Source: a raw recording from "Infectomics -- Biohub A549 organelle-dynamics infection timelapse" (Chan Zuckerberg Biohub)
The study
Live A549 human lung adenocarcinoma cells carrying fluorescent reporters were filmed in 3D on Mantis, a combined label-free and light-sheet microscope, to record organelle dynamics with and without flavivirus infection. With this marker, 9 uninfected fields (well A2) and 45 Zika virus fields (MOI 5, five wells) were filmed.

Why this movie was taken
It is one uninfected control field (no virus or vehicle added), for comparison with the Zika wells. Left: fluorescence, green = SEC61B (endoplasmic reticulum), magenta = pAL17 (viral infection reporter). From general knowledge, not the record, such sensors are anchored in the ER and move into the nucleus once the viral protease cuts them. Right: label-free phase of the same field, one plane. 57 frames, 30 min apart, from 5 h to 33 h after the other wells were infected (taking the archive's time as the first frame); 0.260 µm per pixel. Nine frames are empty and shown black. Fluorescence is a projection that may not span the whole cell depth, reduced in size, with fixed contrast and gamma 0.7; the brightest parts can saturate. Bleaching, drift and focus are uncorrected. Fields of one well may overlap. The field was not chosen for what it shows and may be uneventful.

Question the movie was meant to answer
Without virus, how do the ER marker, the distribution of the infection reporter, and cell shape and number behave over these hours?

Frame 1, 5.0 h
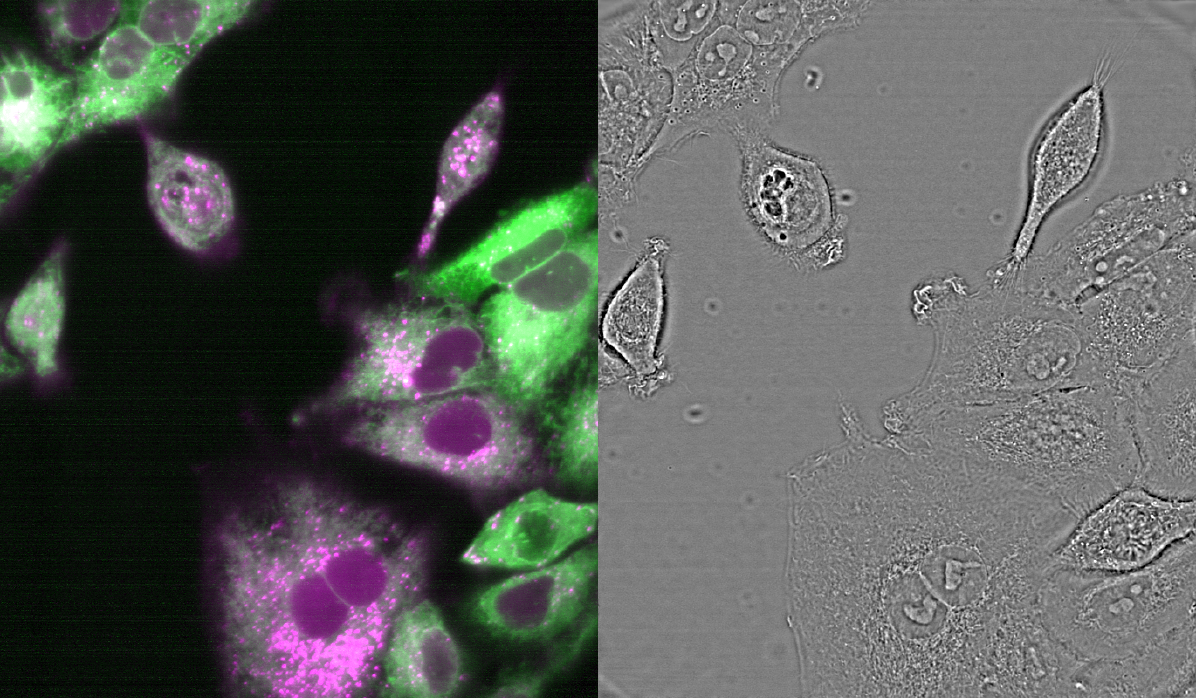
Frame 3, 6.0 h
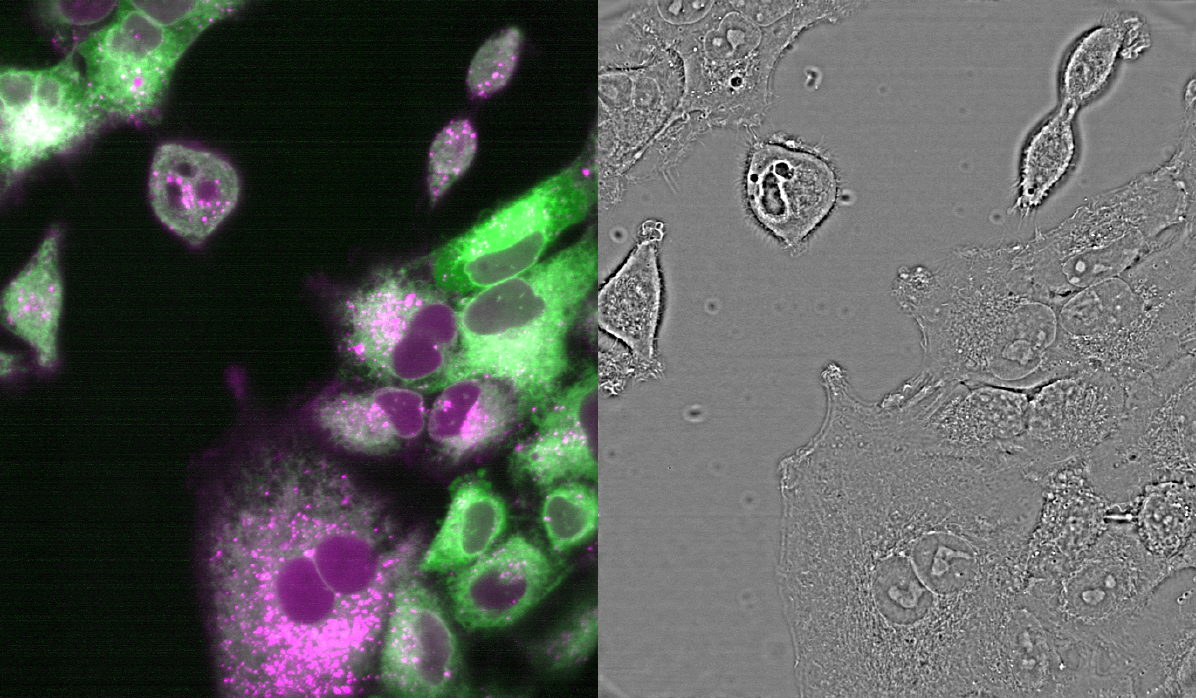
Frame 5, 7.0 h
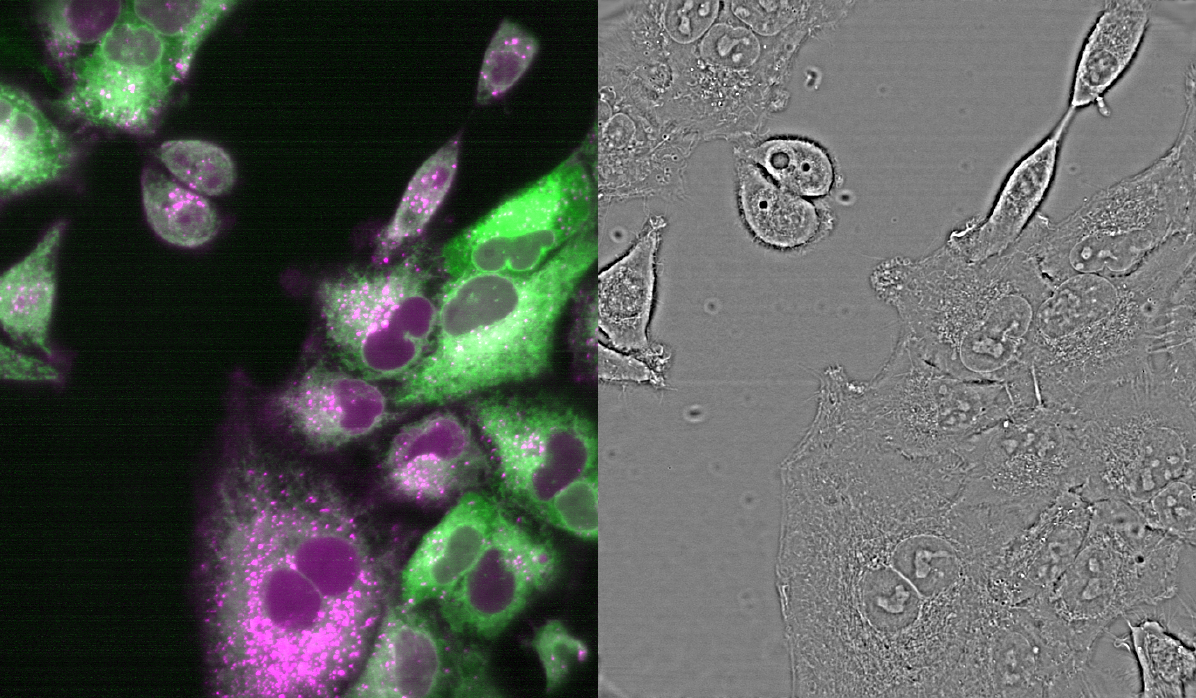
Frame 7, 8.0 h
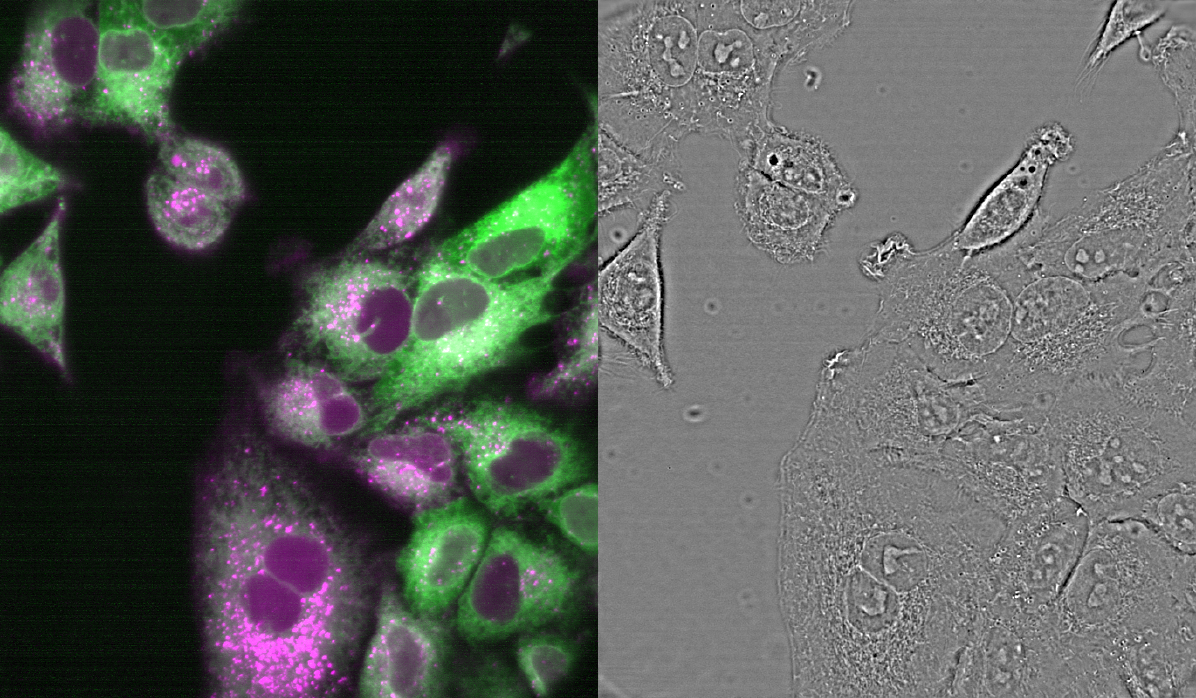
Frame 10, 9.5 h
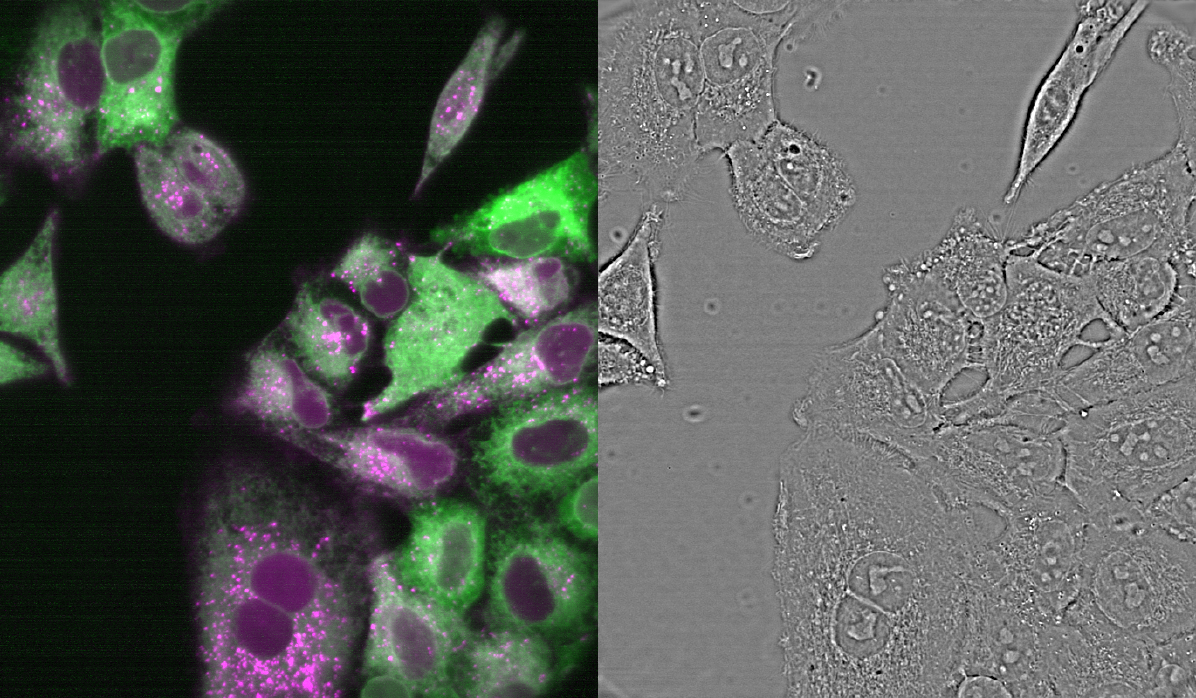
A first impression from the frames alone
PAL17 signal extends into lamellae beyond visible SEC61B, pointing to reporter that is not ER-bound. At 5-8 h faint diffuse pAL17 fringes and ruffles extend past the SEC61B network at the free edge. The same is seen in the leader's protrusion at 17.5-18.5 h and at the rim of the pAL17-bright cell at 18.5-20.0 h. An ER-tethered sensor should end with the ER. A soluble cytosolic pool would explain both this fringe and the nuclear pool that returns after mitosis. Reporter in the plasma membrane, autofluorescence, or ER with little SEC61B are alternatives.

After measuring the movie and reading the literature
Infection sensor outlines some ER-poor cell edges
At some free edges of uninfected cells an infection sensor expected to sit on the endoplasmic reticulum shows beyond the visible ER marker, but at other edges the ER marker shows the opposite bias, so this is probably a property of the overexpressed reporters, and where the extra signal sits is untested.

Not tested: where the extra sensor sits. That needs parental cells, selective permeabilisation or FRAP, and raw stacks. What follows is description plus a ranked guess.

In the main uninfected movie, pAL17 extends to some free edges and fills ruffles seen in phase where the SEC61B network is nearly absent. Of five edges measured there, all five have a higher pAL17/SEC61B ratio than the cell body, four clearly (1.9-fold or more) and the leader's protrusion only 1.15-fold. The bright cell's rim was viewed, not measured.

The pattern does not generalise as one rule. In two other control fields of the same well, only 3 of 9 measured edges lean to pAL17 and 6 of 9 lean to SEC61B (images). These boxes were chosen by eye. Across all free edges the mean bias is small, and absent or reversed in the most pAL17-rich tiles. At the giant cell's left edge, scaling each channel to its own body shrinks the gap from 2-3 µm to at most 1.6 µm, and the ratio does not exceed that of the central body. So the premise that an ER sensor should end with SEC61B is unsafe: SEC61B itself is not a strict outline of the ER, or ER enters these ruffles.

A soluble pool is my leading inference, at about 40%. It rests on one giant cell, whose nuclei share the pAL17 bias, with a lamella-to-nucleus excess of 0.07-0.15, plausible for a thin lamella of unmeasured thickness and dependent on the chosen ER reference. Membrane-borne reporter and sparse ER are each about 25%. In one Zika-infected cell ruffle pAL17 fell about five-fold, while ruffles persisted in phase, but control bodies halve over the same hours and the ruffle fall began before the crude nuclear measure rose. That cell therefore does not show cleavage of the edge pool.

Could processing produce it? The projection may omit depth, and an axial channel offset was not tested; it could dim SEC61B in thin edges. It cannot alone explain edges with ratios of 10 and 0.15 in one frame. Gamma was inverted, SEC61B background is not clipped, SEC61B near its floor makes high ratios imprecise, and some bright bodies approach saturation.

There is no source paper and the record is silent. The nearest paper opened, FlavER, presents its sensor as colocalising with ER before infection; leakage of a tagged ER protein is already known. I score this as an ordinary reporter property, of use mainly as a caution when reading uninfected edge and nuclear signal.

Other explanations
1. Sparse or SEC61B-poor ER, or SEC61B below detection, about 25%. For: matched scaling removes much of the left-edge gap, left-edge ratio does not exceed the central body, SEC61B enters the leader tip and 6 of 14 measured ruffles are SEC61B-biased. Against: ratios of about 7-26 in four of the main movie's and other pAL17-rich edges, and smooth filling of ruffles.
2. Reporter in plasma membrane and endolysosomes, about 25%. For: faint thin pAL17-only streaks in lamellae, bright puncta, and a related sensor with a transferrin receptor transmembrane segment. Against: no clear rim in rounded cells (projected, so weak), retraction fibres not convincingly lit, no account of the nuclear pool.
3. Imaging or autofluorescence as the main cause, about 10%. In-plane registration is within 0.25 px. An axial offset between channels together with a projection that cuts off part of the depth could dim SEC61B in thin lamellae; not tested. Against: in one frame (fov5 frame 1) one edge has ratio 10 and another 0.15, so no single channel offset or uniform autofluorescence explains both. Cell-specific autofluorescence is not excluded without parental cells, although the Zika cell's ruffle fall limits it to at most about 20% of the initial signal in that one cell.

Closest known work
Nearest, opened in passages: PMC9640912, FlavER, an ER-anchored fluorescent protein-NLS protease sensor with an ER-lumen marker. Same: sensor class, live imaging with an ER marker. Differs: U2OS, dengue; its model has reporter and ER marker colocalising in uninfected cells, and the passages read do not examine lamellae. Its deliberately cytosolic version was not cut by the protease. pAL17 may not share the design. What is left as new: only the description of edges in A549 where the two reporters part in either direction.
PMC12393879 (opened in passages): tagged emerin leaves the ER for plasma membrane and lysosome; known kind of leakage, different protein.
PMC12527913 (opened in passages): Sec61beta ER at migrating epithelial edges; no sensor.
PMC12336820 (not opened, abstract opening only): subcellular determinants of orthoflavivirus protease cleavage.

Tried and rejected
In-plane registration error: at most 0.25 px. Relative-threshold profiles remove much of the left-edge gap. Fixed lamella boxes in the Zika cell fluctuated as the cell moved and were replaced by ruffle boxes. Frame 28 leader box missed the body. Giant-cell nuclear boxes at frame 5 in a check and one object at frame 7 in a check are off target. Rounded cells for a membrane rim: inconclusive. My first version said edge colour follows expression and that the Zika ruffle fall argues for cleavage; one ruffle that appeared to belong to a pAL17-rich cell was SEC61B-biased (0.50 against 1.41, fov5 frame 7), and the timing does not show cleavage, so both are weakened.

